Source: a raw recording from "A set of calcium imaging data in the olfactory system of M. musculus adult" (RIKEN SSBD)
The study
Two-photon GCaMP imaging in living adult mice of olfactory sensory neurons and of mitral/tufted cell dendrites in olfactory bulb glomeruli, under controlled nasal airflow. Series vary airflow rate, odor, dilution, and periodic versus continuous flow.

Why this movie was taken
It is one trial of a concentration series with mixtures labelled for acetophenone or guaiacol. The mouse is tracheotomized, with artificial sniffing at one cycle per 0.6 s (inferred). GCaMP3 reports calcium in mitral/tufted cells (dendrites in glomeruli, inferred). Odor: mixture containing acetophenone, 1:8100 (name and dilution inferred from the file label; proportions unknown). Both panels show the same 509 x 24 µm strip, 0.66 µm per pixel. Top: fluorescence, lightly smoothed. Bottom: dF/F against the 48-53 s mean, 4 µm blur: black no change, red +30%, yellow +80%, white +150% or more, blue -25%, cyan -50%; strong changes can clip. 207 frames, 0.106 s apart, each the mean of 3 scans, cover 48.0-69.8 s of a 73 s recording. Odor onset is not recorded; about 55 s is inferred from other trials. No motion or bleaching correction; detector offset not subtracted.

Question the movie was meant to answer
Does mitral/tufted calcium change along the strip when this diluted mixture is presented, and if so where, when and in which direction?

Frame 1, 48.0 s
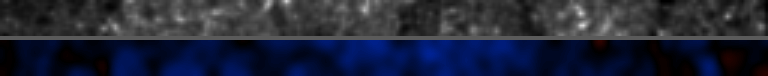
Mitral and tufted cells, the output neurons of the olfactory bulb, extend tufts of apical dendrite into glomeruli. There, olfactory sensory axons carrying the same receptor type release glutamate onto them, while periglomerular and short-axon cells supply inhibition. Depolarization and spiking let calcium into the tufts, where GCaMP3 binds it and brightens, so the signal reports excitation with a lag of a few hundred milliseconds. The tracheotomy separates breathing from nasal airflow, and the pump draws air through the nose about every 0.6 s. In other work airflow alone can drive sensory neurons, so even unscented air may impose a rhythm. The experiment asks which tufts the dilute acetophenone mixture excites or suppresses.

Here, presumably before odor, the tufts are at rest. Resting GCaMP3 fills a grainy neuropil of fine processes, with brighter stretches separated by dimmer gaps. At glomerular widths of roughly 50-100 µm, a 509 µm strip probably crosses several glomeruli, although their borders are not certain. Calcium signal sits modestly below the 48-53 s average over most of the strip, most clearly in the middle, with only faint rises near the ends. This could be the trough of a sniff-locked or spontaneous rhythm; a slight focus shift could also do it, and one frame cannot decide.

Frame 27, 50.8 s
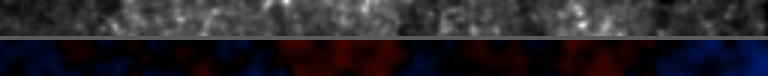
The tufts already follow the artificial sniff without odor, assuming onset is near 55 s. Calcium in the glomerular neuropil rises and falls once every 0.6 s, with left-central peaks at 48.2, 48.8, 49.4, 50.0 and 50.6 s. The swing is roughly 15-20% from trough to peak in most stretches and smaller at the left end and far right, and it leaves no lasting change. An odor response must exceed this background. In other work, respiration-locked bulb activity is traced mainly to sensory neurons that respond mechanically to nasal air pressure [PMC8007577], so odorless airflow probably drives it here.

The stretches do not move in unison. Right-end tufts lead: at 49.8 s they are already rising while most others are at their trough, and at 50.8 s they are nearly back down while the centre is still slightly above average. Left-central tufts follow the right end by a little under 0.1 s and the centre follows them by about 0.05 s. Fine processes hold their places and each stretch keeps its own timing, so motion or focus shift is an unlikely source. Different airflow-driven input, with local inhibition, could set these phases.

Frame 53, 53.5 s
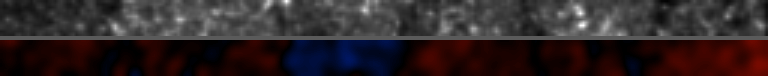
The tufts keep cycling with the sniff, and the order in which the stretches rise is fixed; odor is presumably still absent. Left-central calcium peaks at 51.2, 51.8, 52.3 and 53.0 s, one sniff apart, and most of the strip dips between each pair of peaks. At 50.8 and 52.6 s, three sniffs apart, the right end has already fallen while the centre has not; at 51.7 and 53.5 s, again three sniffs apart, the right end is raised beside a low centre. These are the same moments of the cycle seen repeatedly, not a slower rhythm.

At 53.5 s the dip is confined to a central block about 80 µm wide, bounded by dim gaps, so its dendrites probably belong to one glomerulus with shared sensory input. The right end leads this centre by about 0.14 s. Differences in airflow-driven receptor input or periglomerular inhibition could set this lag. Tufts right of centre peak slightly higher from 51.8 s, near +11-13%, but their troughs stay as deep, so no stretch shows a sustained change.

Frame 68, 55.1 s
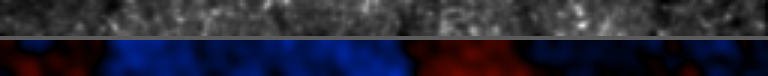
The tufts keep their sniff-locked rhythm, and one probable glomerulus now starts to stand out from it. Calcium across the left-central and central neuropil bottoms out near 54.0, 54.6 and 55.1 s, one sniff apart. The right end still runs ahead, already low at 53.7-53.8 s and back above average at 54.0 s.

Just right of centre, tufts in a stretch about 75 µm wide between dim gaps dip with their neighbours at 54.0 and 54.6 s. At 54.8 s they rise to about +18%, above any earlier peak of theirs, and by 55.1 s they have sunk only to about +7%, whereas every earlier trough reached 6-11% below baseline. Tissue on both sides falls as usual. A phase difference could not keep a whole trough above baseline, so glutamate release driven by the first odor may be adding to their airflow-driven input. The peaks had been creeping up for several sniffs, however, and onset near 55 s is only inferred, so slow drift in excitability remains possible. The central low matches earlier troughs and is not evidence of odor-evoked inhibition.

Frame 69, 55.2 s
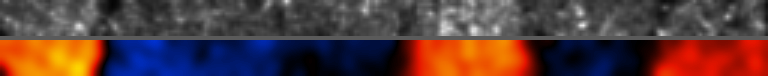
Odor-evoked excitation now very probably breaks through the sniff rhythm in three separate groups of tufts. Within about 0.1 s, calcium in the left-end tufts jumps from near baseline to about +55-60%, the right end goes from around baseline to about +25%, and the stretch right of centre climbs from about +7% to nearly +50%. These rises far exceed the earlier 15-20% sniff swings, and the raw GCaMP3 neuropil brightens too.

Each active stretch ends abruptly at a dim gap, and the roughly 80 µm block between the two right-hand ones stays slightly below baseline. Motion or focus shift would hardly select tissue this way; shared receptor input within each glomerulus would. So steep a rise suggests a synchronous sensory volley that drives bursts of mitral/tufted spikes.

The stretch right of centre had already failed to sink to its usual trough, making an odor contribution at 55.1 s more likely, but its steep rise comes together with the other two. The left-central tufts remain in their usual trough, so inhibition is still unproven.

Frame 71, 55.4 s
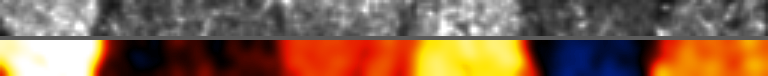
The odor volley now recruits a fourth, probably separate glomerulus. Tufts in the roughly 80 µm central stretch go from slightly below baseline to about +20% at 55.3 s and +35-40% at 55.4 s. They start about 0.1 s after their active neighbours, similar to the centre's lag behind the right end in the sniff rhythm, so later sensory input or weaker receptor affinity could explain the delay.

Calcium keeps building in the left-end tufts, which reach the +150% display limit, while the stretch right of centre slows as it nears +95% and the right end gains more gradually, to about +50%. Different receptor sensitivities and GCaMP3's lag probably shape these slopes.

The left-central tufts merely climb from their trough to about +5%, consistent with the ordinary cycle, and a sharp functional border separates them from the responding centre. The block between the two right-hand responders stays slightly low, about 6% down, when its own sniff peak is due. Lateral inhibition could hold it down, but the dip is within earlier swings.

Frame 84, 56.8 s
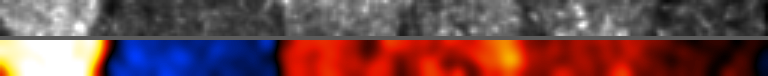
The glomeruli now diverge, as one group of tufts is very probably suppressed while the excited ones follow different time courses. Left-central tufts slide below baseline from 55.6 s and reach about -15 to -17% by 56.4-56.8 s, with their sniff pulse cut to about half. This is the first good evidence for odor-evoked suppression. Periglomerular or short-axon inhibition could cause it, but in other work suppressed mitral/tufted calcium nearly always came with reduced glutamate input [PMC8059884], so loss of sensory drive is at least as likely.

Left-end tufts stay at or near the display limit. The central tufts pulse with each sniff, peaking near +50-55% at 56.0 and 56.6 s and falling to about +22% between. The stretch right of centre holds near +100% until 56.0 s, then falls smoothly to about +30%; the right end peaks near +70% at 55.7 s, pulses once more at 56.4 s and falls to near baseline. Since the left end persists, adaptation or feedback inhibition explains these declines better than odor removal.

The block between them misses its sniff pulses, staying about 8% low until 55.9 s, then pulses to about +14% at 56.2 s and +22% at 56.7 s. It turns while its neighbours are still strongly active, so late sensory drive fits better than release from their inhibition.

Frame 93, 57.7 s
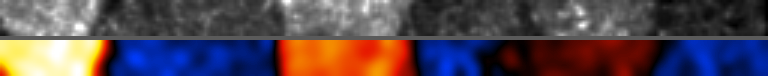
Early responders now run down and undershoot while other glomeruli keep following the odor sniff by sniff. Tufts right of centre drop from about +30% to baseline at 57.2 s and to roughly 10% below by 57.5 s, with a patch near their right border fading last; right-end tufts slip below baseline from 57.2-57.3 s. The left end still exceeds +100%, so odor withdrawal is an unlikely explanation. Receptor adaptation, feedback inhibition or slow potassium currents could curb these cells.

Central tufts pulse to about +50% at 57.1 and 57.7 s, falling to about +20% between, a clear 0.6 s rhythm under odor. The block to the right of the faded stretch rises to about +24% at 57.3 s, roughly 0.2 s after the centre, then declines; sniff-timed input explains this better than release from inhibition, since its neighbours fade without pulsing.

The left end eases off the display limit and shows sniff-timed steps, so its drive or calcium load is slowly falling. Left-central tufts stay about 12-18% down, with small pulses on each sniff, so the suppression is sustained but does not abolish their sniff drive.

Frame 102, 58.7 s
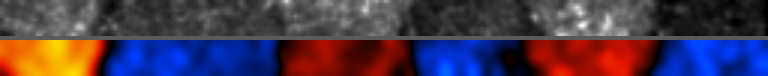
Two glomeruli now follow the odor in alternation, each sniff reaching them at a different phase. Central tufts peak near +45% at 57.7 and 58.4 s and fall to roughly +15-17% at 58.1 and 58.7 s, while the block farther right peaks near +30% at 58.0 and 58.6 s. Their lag is about 0.2 s, although before odor the centre was the slightly later of the two: under odor the centre has moved earlier in the sniff and the far-right block later. Different receptor sensitivities or activation latencies could shift each away from its airflow-driven timing. Because the faded stretch between them stays about 12-17% low throughout, cycle-by-cycle release from its inhibition is a less likely cause.

The left-end tufts step down from about +130% to just under +100% at 58.1 s, recover slightly with the next sniff, then drop to about +60%. Each sniff still supplies calcium, but less than the cells clear, as adaptation or feedback inhibition would produce.

The right end deepens to about 20% below baseline, so its early excitation has become suppression. Left-central tufts also stay low, easing from about -18% to -12% with each sniff across their whole width, so this is residual sniff drive, not light blurred from the active centre.

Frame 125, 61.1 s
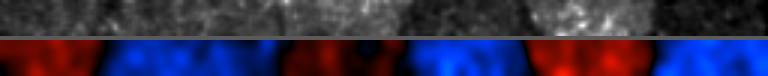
Odor drive still reaches the central and far-right glomeruli sniff by sniff, while the left-end tufts run down. Central tufts peak near +40% at 58.9, 59.6, 60.2 and 60.7 s, falling to about +12-16% between and to about +6% at 61.1 s. The far-right block is lowest, about +10%, at those central peaks and reaches about +28% some 0.2 s later, so their alternation is stable on every sniff. Because the central peaks barely shrink, odor is probably still present.

Left-end calcium also pulses with each sniff, but every peak is lower than the last: about +80% at 58.9 s, +66% at 59.6 s, +47% at 60.1 s and +39% at 60.7 s, ending near +13%. Each sniff still adds input, but adaptation or feedback inhibition leaves clearance winning.

Suppression persists elsewhere. The stretch right of centre and the right end sit about 20% low almost without a pulse, whereas left-central tufts ease to about -8% just after each central peak and sink again to about -16%. Their sniff drive is therefore reduced, not abolished, and suppression differs in kind between glomeruli.

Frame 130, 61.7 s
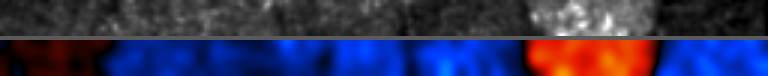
The odor drive probably ends here, and the glomeruli respond in opposite directions. Central tufts should have peaked near 61.3 s, but their calcium keeps sliding, from about +5% to roughly 17% below baseline, the first sniff they have missed since the odor arrived. The sniff itself probably still occurred, because left-central tufts rebound on schedule, almost to baseline at 61.4-61.5 s, before sinking again. Odor removal explains this better than pump failure, and the central undershoot could reflect lingering inhibition or slow potassium currents.

The far-right block instead surges. From about +12% at 61.2 s, its tufts climb to about +45% by 61.6 s, roughly one and a half times their earlier peaks and brightest on the same fine processes, then ease slightly. This may be an off response, as some mitral/tufted cells signal a drop in odor concentration [PMC6397952]. Release from inhibition could drive it, or sensory neurons freed from mixture antagonism, which is widespread in other work [PMC7335155].

Left-end tufts get one weak bump, near +15%, then fall to about +4%. The stretch right of centre and the right end stay suppressed, so release is not general.

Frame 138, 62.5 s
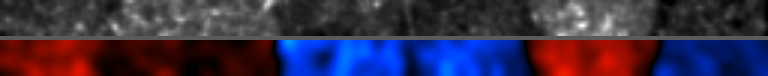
The suppressed left-central tufts now return above baseline, strengthening the case that the odor has ended. Calcium there jumps from about -11% to +9% between 61.8 and 62.0 s, its first clear rise above baseline since suppression began. It eases to about -5% by 62.3 s and rises again at 62.5 s, one sniff later. Airflow input probably drives these pulses again as inhibition lifts or sensory drive returns; post-inhibitory rebound could add to the first.

Left-end tufts drift slightly below baseline and show no matching rise at 62.0 s, then jump to about +17% at 62.5 s. Receptors or synapses recovering from adaptation could restore that sniff response, though residual odor remains possible.

The far-right off response is not a steady plateau: it dips to about +34% at 61.8 s, pulses again to about +45% at 62.1 s and falls to about +20%. The surge therefore rides on the sniff, so airflow-timed input still drives it, and it is already fading. The centre and the stretch right of it stay about 22-25% low, while the right end eases toward -11%. Recovery is glomerulus-specific, but release now extends beyond the far-right block.

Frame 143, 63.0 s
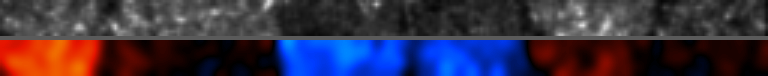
Early-phase glomeruli regain their sniff response, and the left end now overshoots. Left-end tufts peak near +22% at 62.6 s, sink to about +10% by 62.9 s, then jump within about 0.1 s to roughly +40%, brightening the same neuropil. This second, larger pulse one sniff after the first suggests that sensory input is recovering from adaptation. Because it exceeds the pre-odor swings, residual odor acting on sensitive receptors, or heightened excitability, may contribute.

Right-end tufts rise in the same step, from about -13% to slightly above baseline, their first return there since 57.3 s. They had already made a smaller pulse to about -11% at 62.5 s, so both ends regain the sniff together.

Left-central tufts complete an ordinary cycle, from about +12% at 62.6 s to just below baseline at 62.9 s. The far-right block peaks near +24% about 0.1 s later than they do, then fades toward +8%. The centre and the stretch right of it remain about 25% low with at most a trace of a sniff pulse, so inhibition or lost drive persists there.

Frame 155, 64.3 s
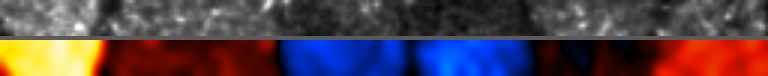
The left-end and right-end glomeruli now overshoot with each sniff. Left-end tufts reach about +70% at 63.2 s, +100% at 63.8 s and just over +105% by 64.3 s, falling to about +40% and then only +57% between. Right-end tufts peak near +5%, +20% and +30% on the same sniffs.

These pulses grow well beyond pre-odor swings, so simple recovery of the airflow response is not enough. Their timing is nevertheless that of plain airflow: left-end peaks again nearly coincide with left-central ones and the right end slightly leads, whereas under odor the left end ran about 0.1 s ahead. Heightened excitability of the airflow response fits this well; sensitive receptors responding to lingering traces of odor remain possible. A fresh full odor pulse is less likely because the other odor-excited glomeruli do not rejoin.

Left-central tufts cycle around or slightly above baseline, much as before odor. The far-right off response fades to near baseline, except for one brighter patch. The centre regains a sniff pulse: from its low near -27% it rises to about -16% at 63.9 s, falls to -23% and rises again. The stretch right of it stays about 25% low and flat.

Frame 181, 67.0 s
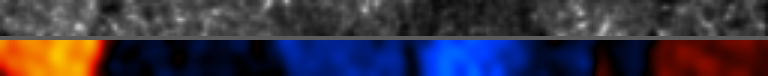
The left-end overshoot reaches its maximum and starts to shrink, while the central tufts climb steadily out of suppression. Left-end peaks go from about +110% at 64.4 s to +115% at 65.0 s and back to about +100% at 66.2 and 66.8 s, with troughs near +60-70%. Right-end pulses keep growing, to about +40%. An overshoot that fades slowly over seconds after the probable odor end fits heightened excitability wearing off or lingering odor clearing; recovery from adaptation alone fits less well.

Central tufts now pulse with every sniff, and each peak is higher than the last: about -12% at 64.4 s, -6% at 65.1 s, -5% at 65.6 s and close to baseline by 66.2-66.9 s, their right half leading. Troughs rise only from about -20% to -16%, so sniff drive has returned to nearly its pre-odor size on a lowered floor. Residual inhibition or slow potassium currents could hold that floor down.

The neighbouring stretch right of centre stays about 25% low without a pulse, so recovery remains glomerulus-specific. Left-central tufts pulse from about baseline to +15-18%, higher than before odor. The far-right block settles within a few percent of baseline.

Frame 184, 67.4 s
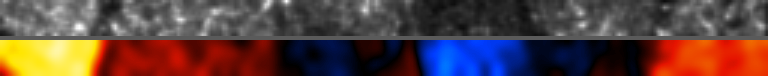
A single sniff now drives the recovering glomeruli in sequence. Right-end tufts rise first, from about +12% to +23% by 67.2 s and +40% at 67.3 s. Left-end tufts jump from about +55% to +80% at 67.3 s and reach +95% at 67.4 s, so they follow the right end by a little under 0.1 s. Central tufts bottom out near -17% at 67.2 s and climb to about -2% at 67.4 s, with part of their right half just above baseline. This order, with the right end before the left end and the centre last, matches the pre-odor rhythm, so the timing of airflow input is back in control even though the sizes of the responses are not.

Left-central tufts climb from near baseline to about +17%, as large as their other recent pulses and about twice their pre-odor peaks. Post-inhibitory excitability or lingering odor could enlarge it.

The stretch right of centre stays about 25% low through the same sniff. Local inhibition, desensitized receptors or a lasting drop in resting calcium could explain this.

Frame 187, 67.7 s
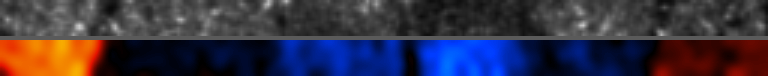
The tufts clear the calcium from that sniff almost together, and each glomerulus falls back to its own level. Right-end tufts, first to rise, already fall at 67.5 s, going from about +37-40% to +9% by 67.7 s. The left end falls over the same interval, from about +95% through +83% to +51%, but starts and ends at a much higher level. As input pauses, pumps and buffers probably remove calcium, with GCaMP3's own decay slowing the visible fall.

Left-central tufts lose their whole +17% pulse and end just below baseline, so its larger size reflects a brief sniff response, not lasting excitation. Central tufts sink from about -2% to -14%. That swing is close to their pre-odor ones but sits lower, suggesting that sniff drive has largely returned while inhibition or reduced resting calcium lingers.

The stretch right of centre stays about 25% low throughout. The far-right block only touches baseline near 67.5 s, then dips to about -5%, an ordinary, slightly later cycle.

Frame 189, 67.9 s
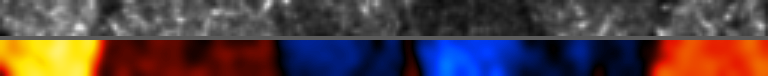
The next sniff restarts the same sequence, with the right end again ahead of the left. Right-end tufts go from about +9% to +27% by 67.8 s and +40% by 67.9 s, while left-end tufts rise only slightly at first and jump from about +57% to +85% in the last step. Both rises come about 0.6 s after those near 67.3 s, and their raw neuropil brightens too. Airflow probably triggers sensory glutamate release slightly earlier in the right-end glomerulus. The right-end pulse is as large as the last; the left-end trough it rose from is a little lower than one sniff earlier, so the late overshoot there is still slowly running down.

Left-central tufts climb from just below baseline to about +11%. Their first faint rise precedes the left-end jump, so it is unlikely to be light blurred from that neighbour.

Central tufts go from about -14% through -16% to only -9%, as expected for their later phase. The stretch right of centre stays about 25% low, and the far-right block remains slightly below baseline.

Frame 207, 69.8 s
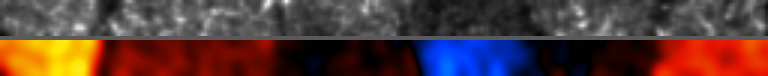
The tufts keep a steady post-odor sniff rhythm, and the centre regains baseline at its peaks. Left-end, right-end and left-central calcium rises together near 68.0, 68.6, 69.2 and 69.8 s and falls between, so one airflow cycle still drives them all. The left-end overshoot is slowly running down: its peaks sink from about +90% at 68.0 s to +80% at 69.2 s and its troughs from about +45% to +41%, while right-end peaks ease only from +40% to about +37%. Lingering odor or heightened excitability is probably fading.

Central tufts reach baseline at 68.0 s, +1% at 68.7 s and +3% at 69.3 s, and their troughs lift from about -14% to -12%. Peaks and troughs therefore rise together sniff by sniff, so recovery is real, yet the troughs are still a little deeper than before odor, leaving residual inhibition or lowered resting calcium.

The stretch right of centre stays about 25% low without a pulse, so its suppression outlasts the movie. The far-right block cycles between about -9% and baseline, within ordinary swings.

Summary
Mitral/tufted cells sum sensory glutamate and local inhibition in each glomerulus, and GCaMP3 reports the resulting calcium. Before odor, the tufts swung about 15-20% in most stretches with a strict 0.6 s rhythm, the right end leading the centre by about 0.14 s. At 55.2 s, the left end (past +150%), right of centre (to about +100%) and right end (to about +70%) were excited together, the centre 0.1 s later; right of centre had already been slightly lifted from 54.8 s. From 55.6 s the left-central tufts were suppressed, though they kept a small sniff pulse.

The responses then diverged. Tufts right of centre and at the right end fell below baseline by about 57.4 s, probably through adaptation, lost input or inhibition, while the left end ran down by 61 s. The centre and far-right block alternated in each sniff, the centre earlier and the far-right block later than in their pre-odor timing. Near 61.3 s the centre missed its pulse and the far-right block surged to about +45% over two sniffs, probably an off response. Afterwards the two ends overshot with each sniff (left to about +115% at 65.0 s, then slowly declining), left-central tufts resumed cycling, and the centre regained its sniff pulse from 63.9 s and climbed back step by step. The stretch right of centre stayed about 25% low to the end.

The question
Calcium clearly changes along the strip, in both directions and glomerulus by glomerulus. Excitation appears at 55.2-55.4 s at the left end, centre, right of centre and right end. Left-central suppression runs from 55.6 to about 61.8 s, and the early responders turn below baseline from about 57.3 s. The far-right block rises from 56.0 s and surges at 61.2-62.1 s; overshoot at the left end begins at 63.0 s and at the right end by 63.7 s, lasting to 69.8 s.

The movie therefore answers where, when and in which direction clearly, but links this to the odor only partly. Onset and offset are inferred, and there is no blank trial. A trial with the same mixture at 1:2700 repeats almost the whole sequence at the same times. In a guaiacol-mixture trial the onset comes about 0.3 s later and the centre's last pulse is late by a similar amount, which fits an odor pulse of roughly 6 s. Display clipping hides the left-end peak in dF/F, but raw fluorescence there peaks near 55.8 s and then declines. The uncorrected detector offset probably makes the percentages underestimates.

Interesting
1. The two ends overshoot sniff by sniff after the probable offset, although the right end had been suppressed. Their timing has returned to that of the odorless airflow rhythm, which favours a strengthened airflow response, but lingering odor is not excluded. The overshoot is clear and repeats in the 1:2700 trial; its cause is uncertain. Recording odor at the nostril and imaging sensory axons in the same glomeruli would separate the explanations.

2. The far-right block surges as the centre loses its pulse, and does so at the same time in the 1:2700 trial. In the guaiacol trial the same block is instead strongly excited (to about +140%) and shows no such surge. This could be disinhibition, or receptors freed from a competing mixture component, since antagonism between odorants is widespread in sensory neurons [PMC7335155]. I am confident of the surge, less that it is an off response. Varying odor duration, presenting components singly and blocking GABA receptors would test it.

3. Tufts right of centre go from about +100% to 25% low for over 10 s without a sniff pulse, while neighbours recover. All three trials show this, yet each begins with the stretch pulsing normally, and its brightness at the start of this trial is close to that in the 1:2700 trial. If file numbers follow recording order, the loss reversed between trials, so bleaching is unlikely. Receptor desensitization, lasting inhibition or lowered resting calcium could explain it; in other work, suppressed mitral/tufted calcium usually came with reduced glutamate input [PMC8059884], and habituation was traced to the sensory neurons [PMC4585128]. Confidence in the mechanism is low. Longer recordings, blank trials and sensory-axon imaging would help.

